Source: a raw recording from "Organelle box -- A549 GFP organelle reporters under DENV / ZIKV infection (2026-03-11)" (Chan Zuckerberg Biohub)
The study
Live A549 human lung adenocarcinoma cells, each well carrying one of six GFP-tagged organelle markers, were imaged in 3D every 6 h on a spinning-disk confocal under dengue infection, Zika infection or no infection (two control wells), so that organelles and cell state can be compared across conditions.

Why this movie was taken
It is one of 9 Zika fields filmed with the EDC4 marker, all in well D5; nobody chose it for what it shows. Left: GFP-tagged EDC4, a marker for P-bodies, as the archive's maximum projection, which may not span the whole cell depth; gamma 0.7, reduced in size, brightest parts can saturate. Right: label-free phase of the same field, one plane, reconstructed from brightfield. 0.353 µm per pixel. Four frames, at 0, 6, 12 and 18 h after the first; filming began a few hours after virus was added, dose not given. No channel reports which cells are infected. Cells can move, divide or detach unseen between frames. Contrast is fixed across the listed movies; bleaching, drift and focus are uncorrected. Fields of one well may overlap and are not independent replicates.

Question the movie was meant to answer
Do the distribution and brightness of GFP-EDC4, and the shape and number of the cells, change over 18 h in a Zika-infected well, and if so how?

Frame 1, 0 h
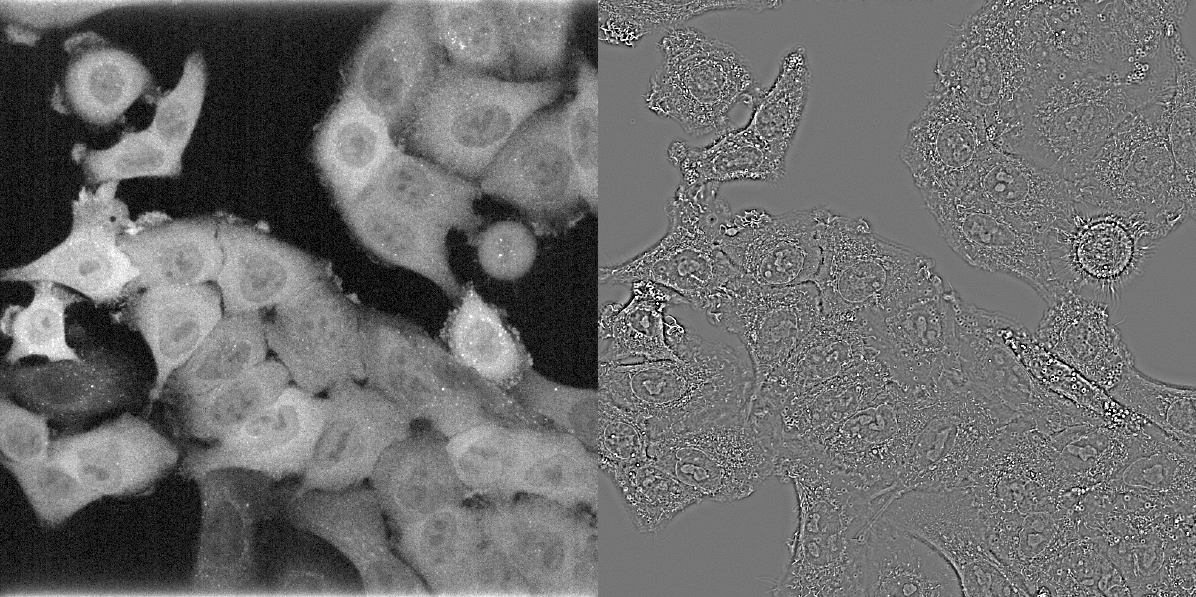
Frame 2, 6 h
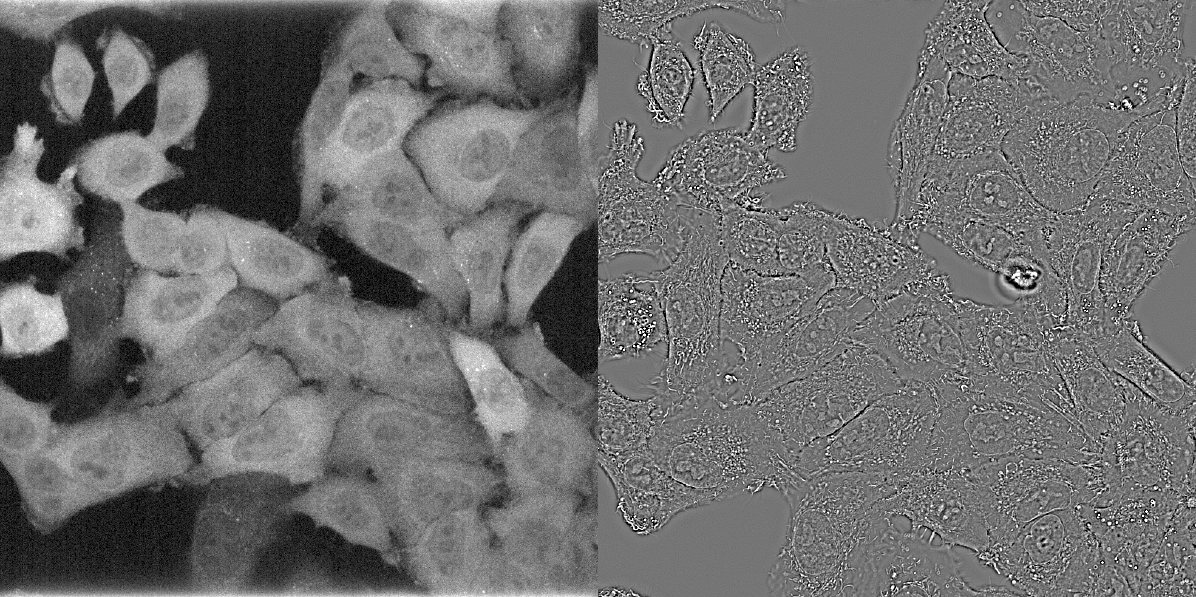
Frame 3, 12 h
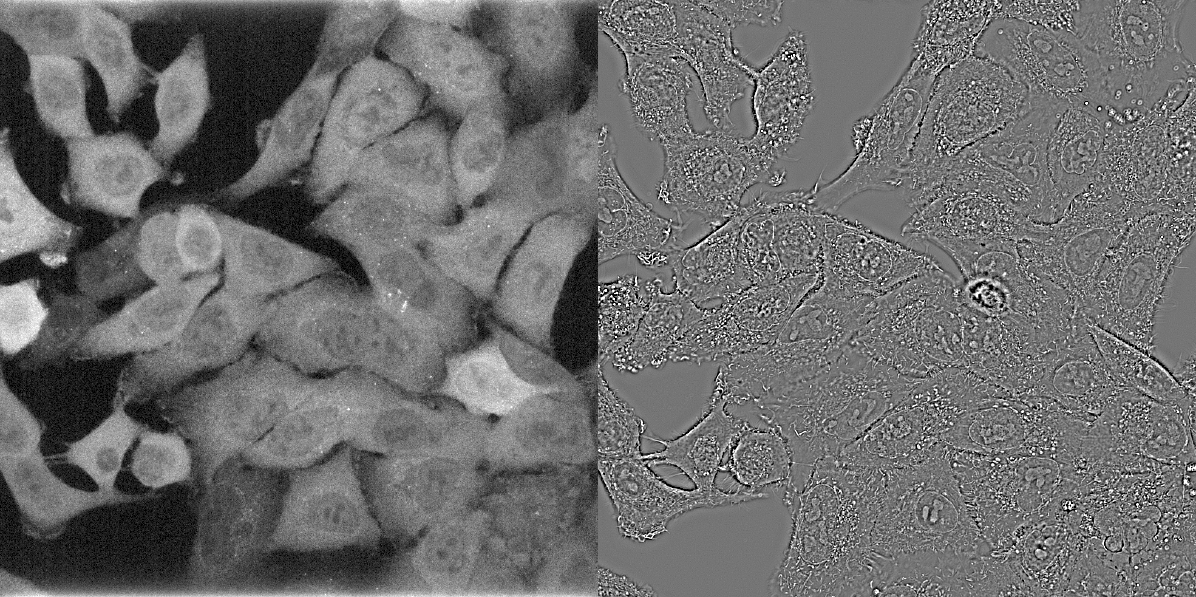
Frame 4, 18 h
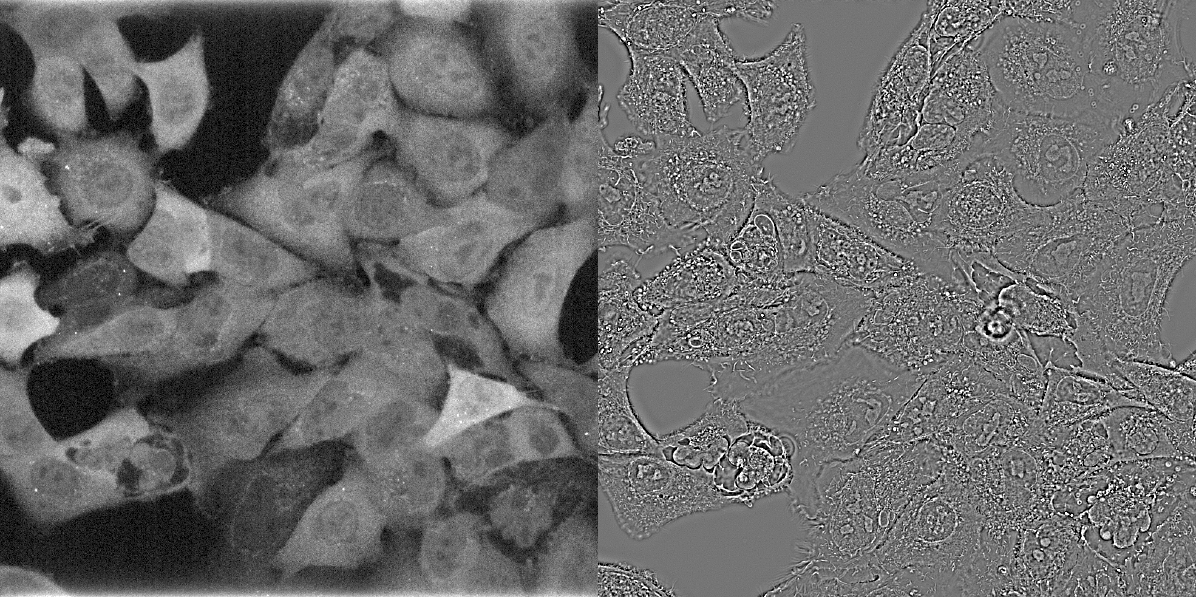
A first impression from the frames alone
A compact pair gives way within 6 h to a body of large GFP-free vacuoles around rounded GFP-positive lumps: paraptosis-like death or cell-in-cell engulfment. Seen: at 12 h two small compact cells lie here, and the phase outline is already heavy around the rounder one. At 18 h the site holds large compartments that exclude GFP-EDC4, with smooth GFP-positive lumps between them and a neighbour's cytoplasm curving around the outside. Known: Zika can drive ER-derived vacuolation, and an engulfed cell sits inside a fluid-filled vacuole that excludes host cytosol. Inference: retained GFP argues against simple lysis. Rounded GFP-positive lumps inside dark spaces fit engulfed cells or fragments at least as well as swollen ER in one cell. If the pair was newly divided, low adhesion after mitosis could favour engulfment.

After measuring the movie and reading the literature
Lung cells in Zika well fill with vacuoles
Between 12 and 18 hours of filming, two compact lung cells in a Zika-treated well filled with large compartments that exclude most of the GFP; similar cells appear in all three fields viewed from that one well and in none of three dengue or uninfected fields, which fits known Zika vacuolation better than one cell swallowing another, although cause and mechanism were not tested.

First, what is missing: no z-stack, membrane, ER, lysosome, infection or death marker is available, so mechanism and viral cause are untested.

The observation is real, in one pair of cells. At 6 h the lower-left site holds one large cell with one visible enlarged nucleus; at 12 h two compact, bright cells stand there, probably its daughters (inference). By 18 h both have changed. The right one is a body of several sharply outlined compartments around a lobed GFP-positive centre inside a thin shell; the left one has dark pockets flanking a lobed mass. At 2 of 3 sampled compartment points GFP fell from 0.40-0.45 to 0.11-0.145, against background of 0.035-0.047 and neighbouring cytoplasm of about 0.36. The third and largest patch was already open space at 12 h, so part may be trapped fluid. A maximum projection would tend to hide vacuoles, not create them, but could merge a neighbour into the rim or hide a nucleus.

The central mass contains one rounded, granular, GFP-dimmer disc that looks like a nucleus, with two smooth lobes; no separate host nucleus is seen bent around it. That favours one cell whose centre has been pressed inward by peripheral vacuoles. In ZIKV_5, flat single cells ordinary at 12 h show, at 18 h, compartments around an intact central nucleus. ZIKV_7 has a clear example at its left edge. By eye, 3 of 3 fields of the one Zika well have such cells and 0 of 3 dengue or uninfected fields do. Phase-contrast area at 18 h was 0.060-0.068 against 0.005-0.009, but it also catches rounded cells and ZIKV_7 started high. A dark-patch detector showed no Zika excess because it counted cell gaps.

So vacuolation is better supported (0.75) than engulfment (0.13), which the reader rated at least as likely. 'Death' is not shown: GFP is retained and the film ends. ER origin and viral cause are inferred from literature; one well per virus and unblinded scoring limit the comparison.

The record does not mention this. Zika vacuolation with paraptosis-like death is reported for myoblasts and neural progenitors in papers opened here, and for HeLa cells, fibroblasts and astrocytes as cited there; the original 2017 report could not be opened. I found no text describing it in A549, but searches were limited. What is left as new is the cell line and the live, label-free view. Vacuolation after division is possible at 2 sites but not required.

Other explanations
Cell-in-cell engulfment (entosis-like), 0.13. For: a rounded lump in dark space with a thin GFP rim; a neighbour's process lay under the pair at 12 h; probable recent division. Against: one nucleus-like disc, no crescent host nucleus seen, several separate compartments, and similar compartments around a cell's own nucleus in ZIKV_5. A projection could hide a second nucleus, so the z-stack is needed. 
Gaps between cells or fluid trapped under neighbours, 0.07. For: open spaces beside the pair at 12 h, including the site of the largest dark patch. Against: the other 2 of 3 sampled points were cytoplasm at 12 h (0.40-0.45 to 0.11-0.145) and have heavy curved phase outlines. 
Apoptotic blebbing or lysis, 0.05. For: smooth rounded lobes. Against: GFP retained, footprint still spread, no scattered fragments. 
As to cause: a well-specific or culture-stress effect unrelated to virus cannot be excluded with one Zika well; the Zika fields, ZIKV_7 most, were already not lower than others in phase contrast at 0 h.

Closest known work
Nearest opened: PMC7508361 (passages), Zika-infected primary human myoblasts, caspase-independent effect with paraptosis-like vacuolation at 48 h by electron microscopy; same phenotype class, different cell type and method. 
PMC9555206 (opened at passages): Zika vacuoles, called a signature of paraptosis, in neural progenitors; cites Monel et al. 2017 for HeLa, foreskin fibroblasts and astrocytes. 
Monel et al. 2017 (PMC5470047; tried, not in the open collection): 'Zika virus induces massive cytoplasmic vacuolization and paraptosis-like death'; known here only through citing papers. 
PMC6971992 (review, opened at passages): time-lapse and electron microscopy of ER-derived vacuoles and paraptosis-like death in Zika infection. 
PMC9431523 (opened at passages): Zika cytopathic effect in A549 by impedance; the passages read do not describe vacuoles. 
PMC13288479 (opened): Zika in A549, aggresomes; no match for vacuol or paraptosis. 
PMC5505699 (opened at passages): mitosis can drive entosis in adherent epithelial cells, the closest support for engulfment; no virus in the passages read. 
Left as new: only the cell line (A549) and the live view by GFP exclusion plus label-free phase.

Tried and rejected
A detector for dark GFP patches with strong phase rims went against a Zika excess: at 18 h main 43, ZIKV_5 58, ZIKV_7 33 versus DENV_7 53, uninfected 49 and 39. It counted normal gaps between cells, so it neither supports nor refutes vacuoles. A phase-contrast area measure separated the fields at 18 h, but its threshold was chosen after seeing the examples and its gallery includes rounded, blebbing and granular cells, so it is support only. Its gallery also shows round cells overlapping one another in DENV_7, so close cell-on-cell contact is not Zika-specific. Division of the pair could not be proved at 6 h spacing. Searches for Zika with entosis or cell-in-cell and for A549 vacuolation under Zika gave no direct report in the text read; that absence is weak evidence.

